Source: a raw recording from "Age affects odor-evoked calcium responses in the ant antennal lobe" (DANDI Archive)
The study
The authors image the antennal lobe of living clonal raider ants (Ooceraea biroi) by volumetric two-photon microscopy and ask whether odour coding differs between young, nurse-like ants (about two weeks old) and older, forager-like ants (about two months old). Ants receive five general odorants, two alarm pheromones or paraffin oil solvent.

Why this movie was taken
It is one of many trials across ages, odours and concentrations, not chosen for what it shows. This 60-day-old worker (clonal line B; ie1-DsRed, ObirOrco-QF2, 15xQUAS-GCaMP6s) received 48% propionic acid, a general odorant, triggered from 2.4 to 7.4 s. GCaMP6s reports calcium in Orco-positive olfactory sensory axons in the glomeruli of the right lobe; up is lateral, right anterior. Top: mean of 4 planes 25-70 µm deep; bottom: 85-130 µm. Left: fluorescence; right: dF/F against the first 3 volumes (dark grey none, brighter a rise, black a fall). There are 40 volumes, 1.21 s apart, 0 to 47.18 s; pixels 0.385 µm. Only 8 of 33 planes are used, so some glomeruli are missed. Planes are aligned in x and y only; depth shifts can cause flicker or mottling, and bleaching slow dimming.

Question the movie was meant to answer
Does calcium in the glomeruli of this older ant change around the odour, and if so where, when and in which direction?

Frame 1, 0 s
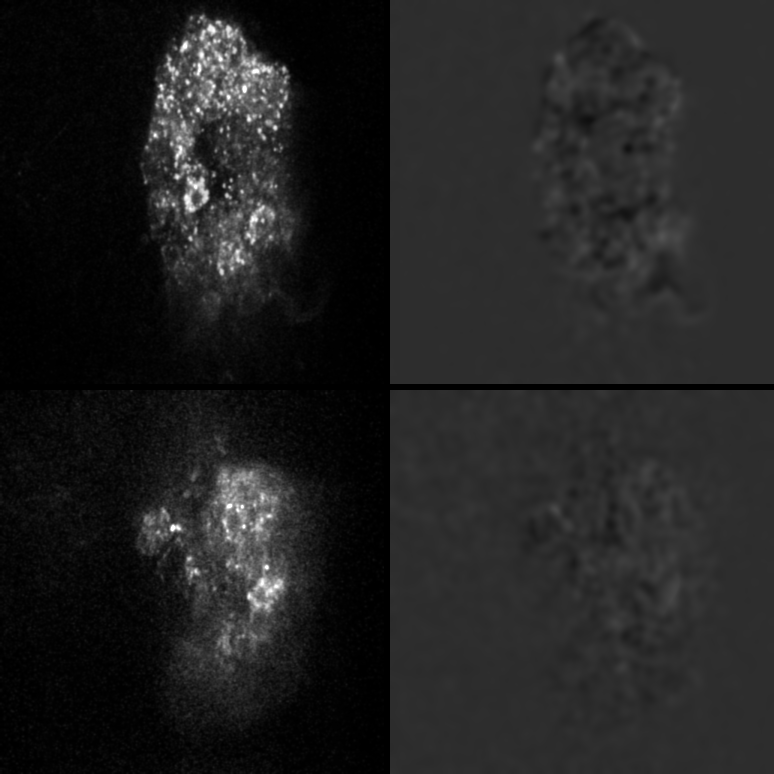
The antennal lobe is the ant's first odour relay. Axons of olfactory sensory neurons enter from the antenna and end in glomeruli, where they synapse onto projection neurons and local interneurons. Neurons using the same odorant receptor generally converge on one glomerulus, and clonal raider ants have about 500 glomeruli, so an odour's identity can be encoded by which ones are active. Orco is the co-receptor that odorant receptors need to form ligand-gated channels. When an odour opens them, spikes reach the terminals, calcium enters and GCaMP6s brightens; suppressed spontaneous firing could instead dim it. Propionic acid at 48% will test which inputs respond in this older ant. Acids are often detected by ionotropic receptors in other insects, and neurons relying on those without Orco would be invisible here.

For now the lobe is at rest, before odour. Resting GCaMP6s already outlines the axon terminals: densely speckled neuropil laterally in the superficial planes, rim-bright glomeruli nearer the middle and medial side, and in the deeper planes a small posterior cluster apart from the main anterior mass. The dF/F shows only fine mottling, with no glomerulus clearly active; this volume also contributes to its own baseline, so near-zero values are expected.

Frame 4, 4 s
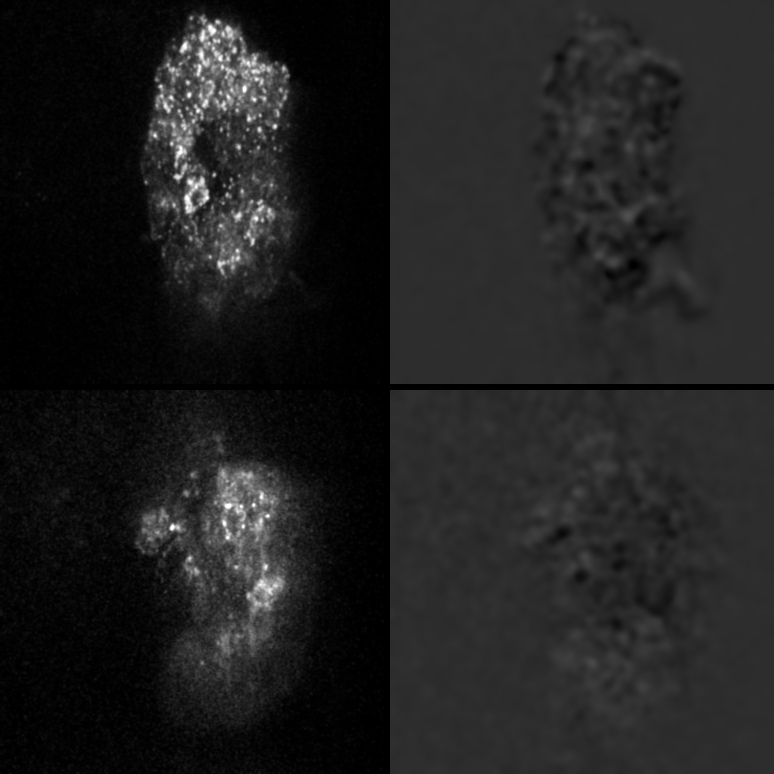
About one second after the odour was triggered, the Orco-positive axons show no clear calcium rise in any glomerulus. The first departure from baseline is mostly downward: small dips are scattered through the superficial neuropil, densest near its medial end and along the anterolateral margin, with a few in the deeper anterior mass and posterior cluster. The glomeruli keep their resting pattern in the fluorescence.

Odour could suppress spontaneous firing and lower terminal calcium, but these dips do not fill whole glomeruli, as a response shared by axons with the same receptor should. They are interleaved with small rises, and light-dark pairs follow the lobe edge and the strand beyond its anteromedial end, so slight tissue movement is the likelier cause. This is also the first volume outside the baseline, so some extra contrast is expected. Odour may still be reaching the antenna, and slow GCaMP6s could lag, so a later response remains possible.

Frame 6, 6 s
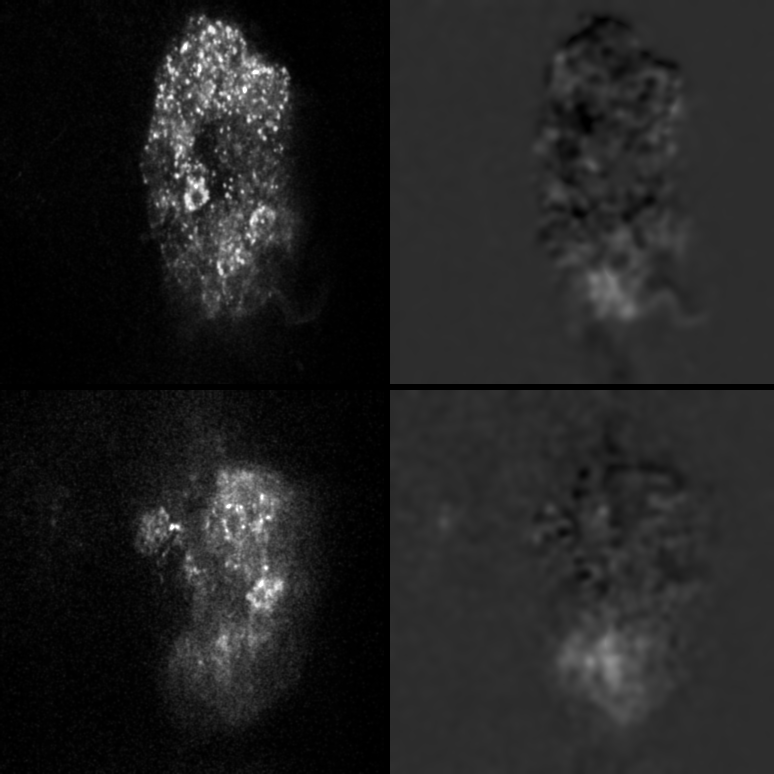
The first sizeable rise in GCaMP6s appears at the medial end of the lobe while odour is still on, but it is not yet clear whether calcium rose there or the tissue moved. About 2.4 s after the trigger only a faint patch had brightened in the superficial medial neuropil. By about 3.6 s that patch is stronger, and a broad, hazy area has risen in the deep medial lobe. If real, this would fit a regional group of Orco-positive axons being recruited, with the deep haze perhaps partly light from terminals above.

Movement is a serious rival. The strand beyond the anteromedial end and a rim-bright anteromedial glomerulus have come into sharper view, while the lateral margin darkens as a thin line at both depths, as a shift or tilt in depth would produce. The posterior cluster shows only mixed speckle, and the scattered superficial dips still do not fill whole glomeruli, so suppression is not supported. A rise that decays after odour, without the strand fading alongside it, would favour calcium.

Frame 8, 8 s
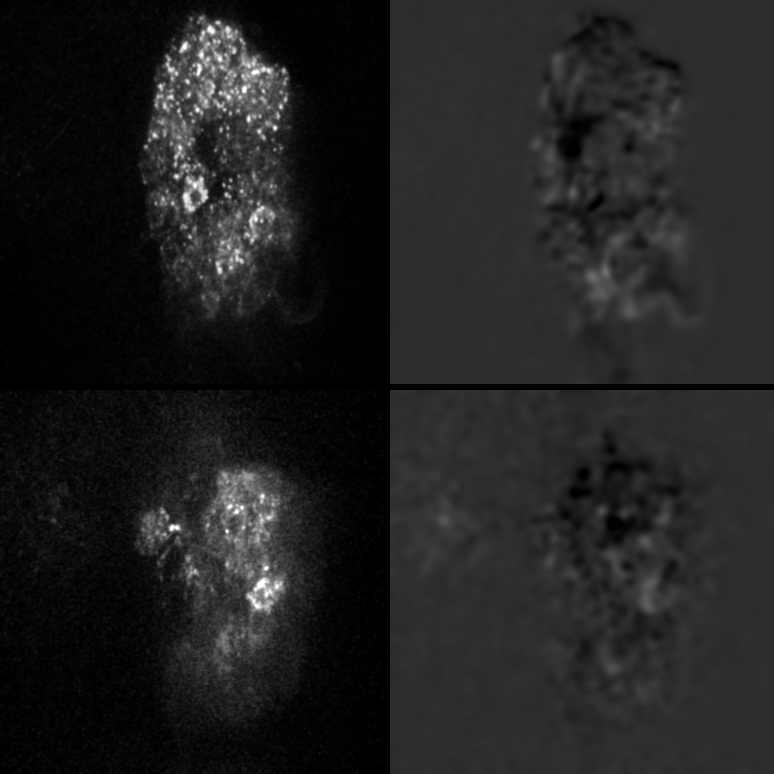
The clearest change timed to the odour now lies outside the glomeruli. In the deep planes, a few spots well posterior to the posterior cluster begin to brighten at about 6 s, and by 8.5 s the dim tissue around them has risen too, by about a quarter at both depths. Calcium entering fine processes there would fit, but nothing shows that they are Orco-positive axons, and odour-triggered movement could also bring them into focus.

Within the lobe the medial rise proves brief. The deep haze is strong in one volume only and mostly gone by 7.3 s, just before the odour switches off, while the superficial patch falls from about 65% to 27% above baseline. The strand stays visible as both fade, but it already varied between resting volumes, so it does not separate calcium from movement. So steep a fall is rather quick for GCaMP6s, and a passing depth shift is likely for the haze.

A rim-bright deep anterior glomerulus brightens from 7.3 s, mainly as a crescent, which fits displacement at least as well as calcium entry. A compact dip beside the dark centre of the superficial lobe, on its posterior side, deepens, and dips spread through the deep lateral mass. Suppressed firing is possible, but nearby streaks and light-dark pairs point to continuing tissue movement.

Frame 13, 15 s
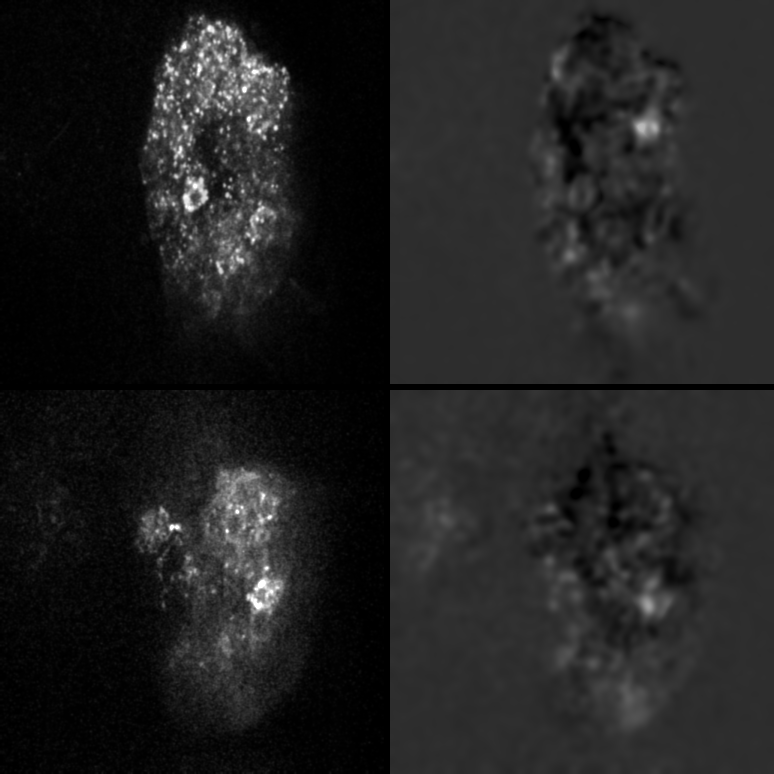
The processes posterior to the lobe reach their peak after the odour has ended. The dim tissue there climbs to about 40% above baseline at 11 s, with fine streaks now visible beside the spots, and is still nearly 30% up at 14.5 s. A rise and slow fall of this kind is what GCaMP6s could report, although these processes lie outside the glomeruli and their identity is unknown.

Inside the lobe, a small, glomerulus-sized group of terminals in the superficial anterior neuropil is the best candidate for a calcium rise. It is faint at 8.5 s, clear at 9.7 s, over 2 s after odour ended, and reaches about 50% by 13 to 14.5 s. The rise stays in one place while surrounding mottling surges at 9.7 s and subsides, which favours calcium over passing movement. However, new bright terminals have appeared along its medial edge, so a lasting depth shift could have brought a brighter glomerulus into these planes. Lingering odour, a rebound after odour or spontaneous firing are the alternatives.

The deep anterior glomerulus brightens more fully than its earlier crescent, but unevenly. The superficial medial patch and the strand fade together by 14.5 s. The deep medial haze returns faintly well after odour, which loosens its link to the stimulus. The posterior-side dip lengthens into a streak, more like displaced tissue than inhibition of one glomerulus.

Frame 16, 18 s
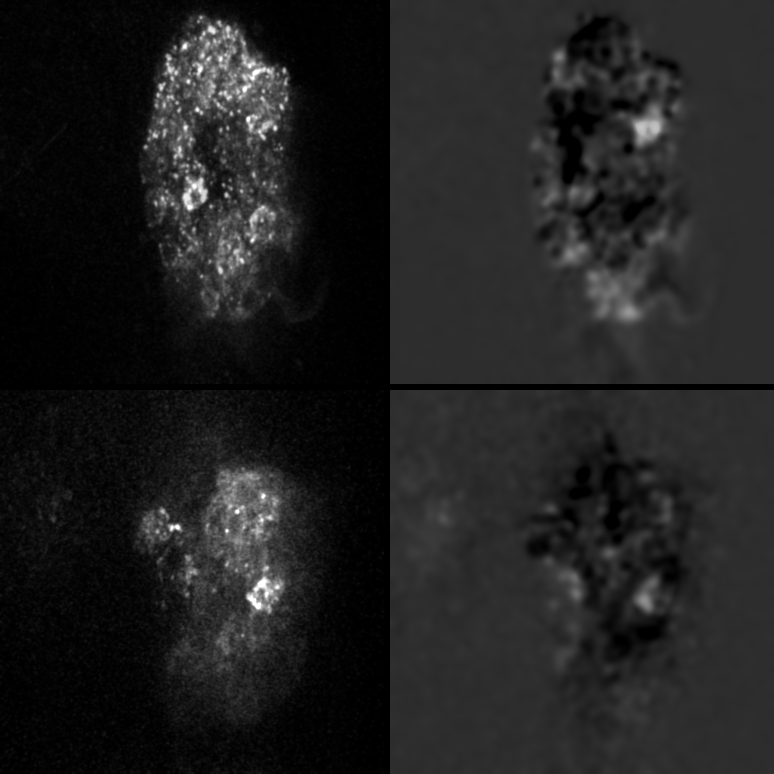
The lobe has probably shifted or tilted in depth, rather than the medial axons taking up calcium again. From about 17 s the superficial medial neuropil brightens abruptly, to about 80% above baseline at 18 s, and its glow resolves into small ring-like glomeruli with sharp edges. The strand beyond it returns as a curved process in the fluorescence itself. In the deep medial lobe the remaining haze has gone and dips appear. Structures that sharpen as they brighten, about 10 s after odour ended, are better explained by movement into focus, and the 6 s medial rise may have had the same cause.

The small superficial anterior group does not follow this shift: it keeps growing, from about 50% to nearly 70%, and remains the best candidate for calcium inside the lobe. A rim-bright glomerulus now stands out more clearly there, however, so a lasting change of focus is not excluded. Dips also widen in the lateral superficial neuropil and through the deep anterior mass, and the posterior-side dip has broadened across several structures, which again looks unlike inhibition of one glomerulus.

Posterior to the lobe, the earlier rise has fallen to less than half its peak, as a decaying calcium signal would.

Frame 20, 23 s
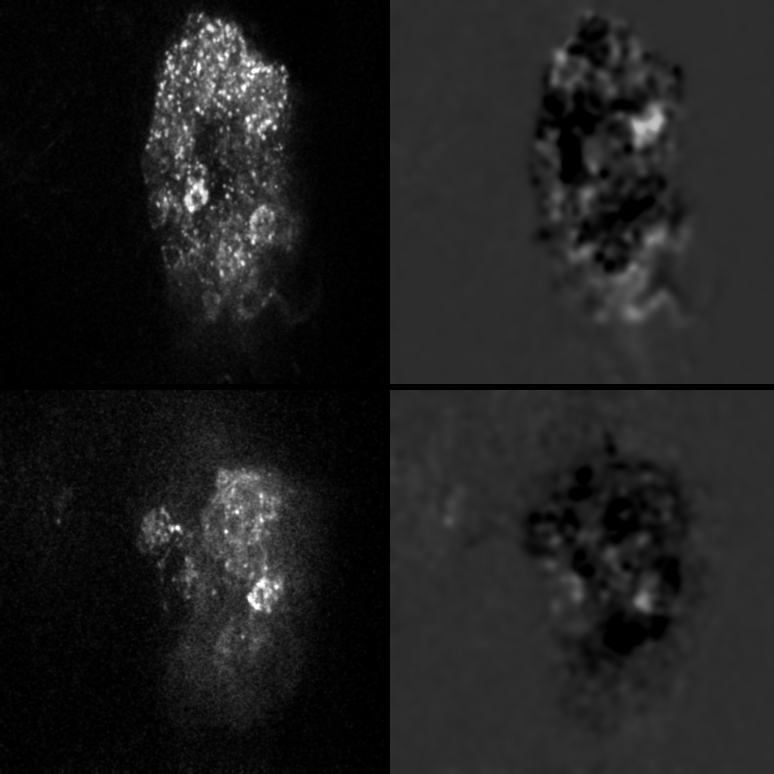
The signal posterior to the lobe has almost run its course: by 21 to 23 s the tissue there is within about 10% of its resting level, leaving a few spots. Its rise around the end of the odour and decay over roughly 10 s still resemble a calcium transient more than anything inside the lobe does.

The lobe itself is still shifting in depth about 16 s after odour ended, and no new glomerulus shows a convincing calcium response. The superficial medial rise fades by about 21 s, then partly returns at 23 s. The strand beyond it changes from a long curve to a tighter zigzag, so a different stretch of the process has probably come into focus. In that same volume, dips deepen in the central deep mass and just medial to the bright deep anterior glomerulus, whose own rise shrinks; this pairing suggests displacement rather than inhibition.

The small superficial anterior group has now stayed bright for about 13 s. GCaMP6s decays within seconds, so a single brief burst would not explain this; the terminals would need continued firing, or a brighter structure has settled into these planes. Its compact outline becomes irregular as the tissue shifts at 23 s, which weakens the calcium reading. The posterior-side dip also persists, equally consistent with a lasting displacement.

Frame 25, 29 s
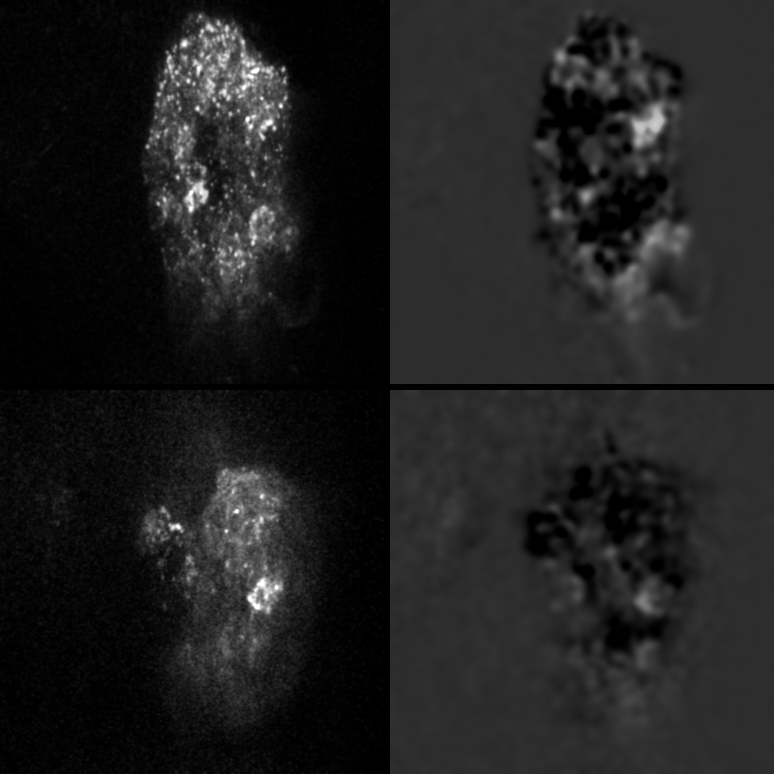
No new glomerular response appears about 20 s after odour ended; the Orco-positive terminals mostly alternate between two states as the lobe keeps moving. Superficial dips ease at 25 and, more clearly, 28 s, then deepen in the next volume, at 27 and 29 s, across many structures at once. Bleaching would not reverse like this, and inhibition would have to switch in many glomeruli together, so small depth movements, perhaps from muscle or haemolymph pulsation, are likelier. By 29 s the posterior-side dip has broken into patches, while the open rim of a nearby glomerulus looks clumped, again pointing to a change of focus. The strand settles into a smoother course after its zigzag, and the medial dip in the deep planes partly recovers.

The small superficial anterior group, now about 19 s after it emerged, is steadier than its surroundings but not independent of them. It weakens a little at 28 s, when the dips ease, and steps up to over 70% above baseline at 29 s, when they deepen. That coupling leans towards a lasting displacement that the small movements partly undo. Sustained calcium remains possible, but its link to propionic acid is unproven.

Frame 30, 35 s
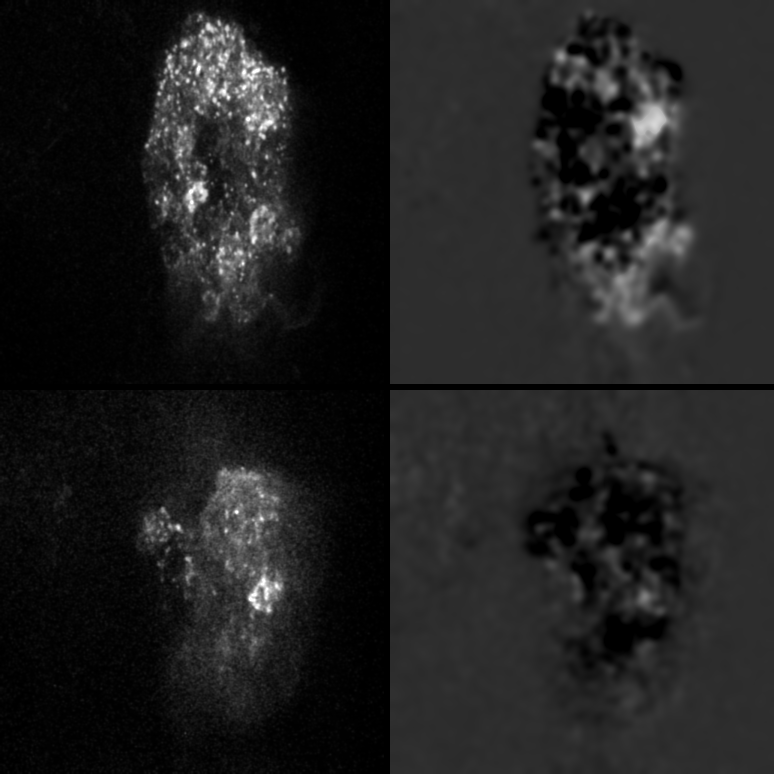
The lobe moves back towards its earlier position at 33 s and away again at 34 and 35 s, and no Orco-positive glomerulus shows a new, convincing response about 28 s after odour ended. Dips in the superficial neuropil and deep posterior cluster become shallower and then return together, which fits tissue motion better than coordinated inhibition. At 35 s the superficial medial neuropil brightens sharply and fine, loop-like terminals stand out at its edge, as they did at 18 s, so axons have more likely moved into the plane than taken up calcium. The deep medial lobe stays below its resting level throughout and does not answer this change.

The small superficial anterior group has now been bright for about 25 s. It holds level to 33 s, while the dips are easing, then steps up to nearly double its resting brightness by 35 s as they deepen. Over the same seconds the rise spreads laterally across a larger, rounder glomerular outline. Growth in steps with the tissue, so long after odour, leans further towards a lasting change of focus, though sustained calcium remains possible.

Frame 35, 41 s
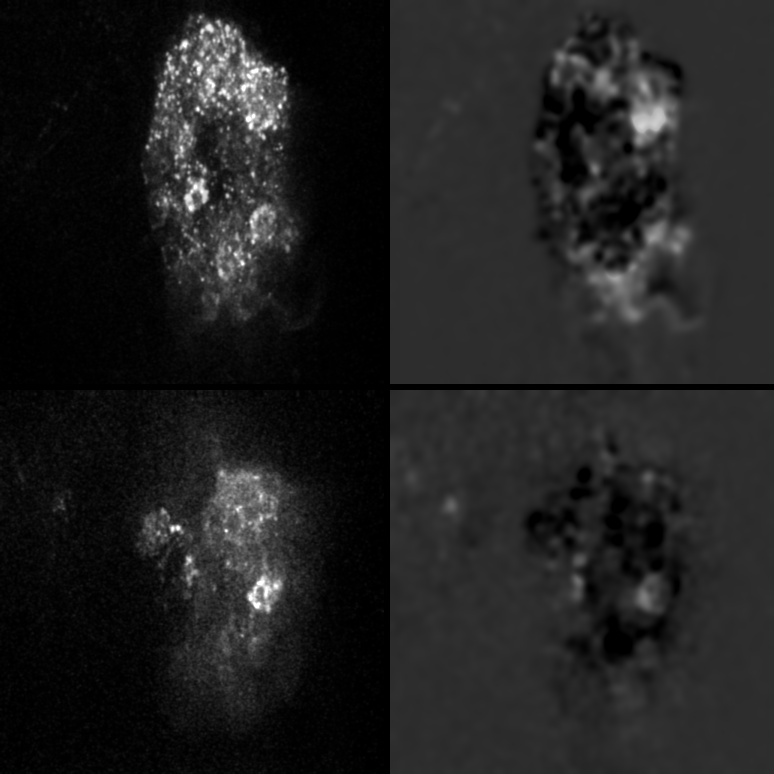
The lobe keeps moving between depths, with a slow drift partly back towards its starting position, and no Orco-positive glomerulus shows a response that can be tied to propionic acid, now 34 s after the odour ended. From 36 to 41 s superficial dips ease slightly and unevenly, which argues against bleaching as their main cause. The superficial medial neuropil flares at 39 s, falls by half one volume later and flares again at 41 s, too fast for calcium clearance alone.

Posterior to the lobe, one compact spot brightens again in the deep planes and a faint line appears nearby and in the superficial fluorescence. Unlike the broader rise around the odour, this comes without a general rise in the surrounding deep tissue, so these structures are probably entering focus.

The deep anterior glomerulus brightens again from 39 s and is fuller by 41 s, with its rim clear but the dip just medial to it still present. Late spontaneous firing is possible, but that pairing favours displacement.

The superficial anterior group stays bright, about 31 s after emerging. Its brightness and lateral spread have levelled off, with a rounder glomerular outline now plain, which fits a structure that has come to rest in these planes without excluding sustained calcium.

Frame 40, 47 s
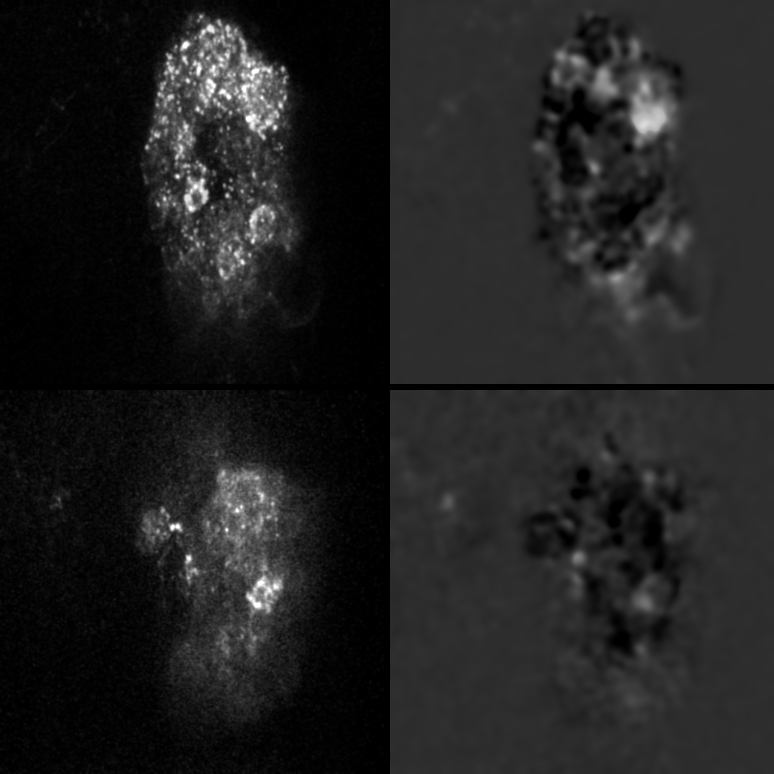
The recording ends with no Orco-positive glomerulus showing a response convincingly tied to propionic acid, about 40 s after the odour ended. The lobe is still moving: dips deepen again across the superficial neuropil and posterior cluster at 42 s, then ease by 45 to 46 s. The superficial medial neuropil brightens at 45 s, fades one volume later and partly returns at 47 s, too fast for GCaMP6s decay alone and more like axons moving through focus. The deep anterior glomerulus loses part of its rise and becomes patchy. The superficial lobe finishes slightly brighter than it started and the deep lobe slightly dimmer but recovering, which bleaching alone would not give.

The superficial anterior group remains bright, about 37 s after emerging and through all these swings. Sustained firing cannot be excluded, but its late onset, lack of decay and changing outline make a lasting displacement more likely.

This trial therefore leaves the question open for the glomeruli: a weak response could be masked by movement, lie in unsampled planes or use Orco-independent receptors.

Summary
Olfactory sensory axons carry odour signals from the antenna into glomeruli, where Orco-dependent activity should raise terminal calcium and suppressed firing could lower it. At rest (0 s), GCaMP6s already outlined speckled lateral neuropil, rim-bright glomeruli and a separate deep posterior cluster. During propionic acid (2.4 to 7.4 s), the first dips were scattered. A superficial medial rise appeared at about 4.8 s and strengthened at 6 s beside a deep medial haze that lasted essentially one volume. Fine structures posterior to the lobe, outside the glomeruli, brightened from 6 to 7.3 s, peaked at about 40% at 11 s and had largely decayed by 21 s. A small superficial anterior group brightened from about 9.7 s, grew in steps to nearly double its resting level by 35 s while spreading laterally, and stayed bright to 47 s. A deep anterior glomerulus brightened unevenly from 7.3 s and then fluctuated. Medial glomeruli and a curved process that repeatedly sharpened and blurred, and dips that eased and returned together, indicate that the lobe was moving in depth. Movement, rather than coordinated excitation or inhibition, probably explains most changes inside it.

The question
The movie answers only partly. No sampled glomerulus shows a strong rise that begins with odour and decays afterwards. The medial rise at 4.8 to 6 s has the best timing, but equal or larger rises recur at 18, 35 and 39 s. In another trial of this ant, with isopropanol, the same place rises and falls repeatedly throughout. The superficial anterior rise is the most persistent, but becomes clear over 2 s after odour ended and never decays; in a second propionic acid trial of this ant the same area brightens only late, mostly after 25 s, so it is not locked to odour. Dips (8, 18, 35 s) do not convincingly follow glomeruli, so inhibition is unsupported. The one rise and decay near the odour lies posterior to the lobe and cannot be assigned to glomerular input. Weak, unsampled or Orco-independent responses remain possible, and one trial says nothing about age.

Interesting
1. Dim tissue posterior to the lobe rises around odour and decays over about 10 s. Similar rises occur near the odour in five other trials, with three odorants between them, while a nearby posteromedial area stays flat. Calcium in fine processes outside the glomeruli is plausible (moderate confidence), but whose processes they are is unknown, and movement or a response to airflow is not excluded. Solvent trials, a calcium-insensitive reference and cell-type labels would test this.

2. The superficial anterior group keeps its rise for about 37 s. This could be continued firing, but a brighter structure moving into focus is more likely (moderate to high confidence), since its steps follow the tissue movement and the same area brightens at an unrelated time in a repeat trial. Alignment in depth would separate the two.

3. Several glomeruli are bright at the rim and dim inside at rest, clearest at 0 and 47 s. Sensory terminals may concentrate in an outer shell: in honeybees, one class of sensory axons is mainly restricted to the outer regions of glomeruli, while projection neurons fill the whole glomerulus (PMC4148592). The pattern is clear, but the explanation is tentative; a dim centre could also reflect optical sectioning. Full-depth imaging with synaptic and projection-neuron labels would test it.

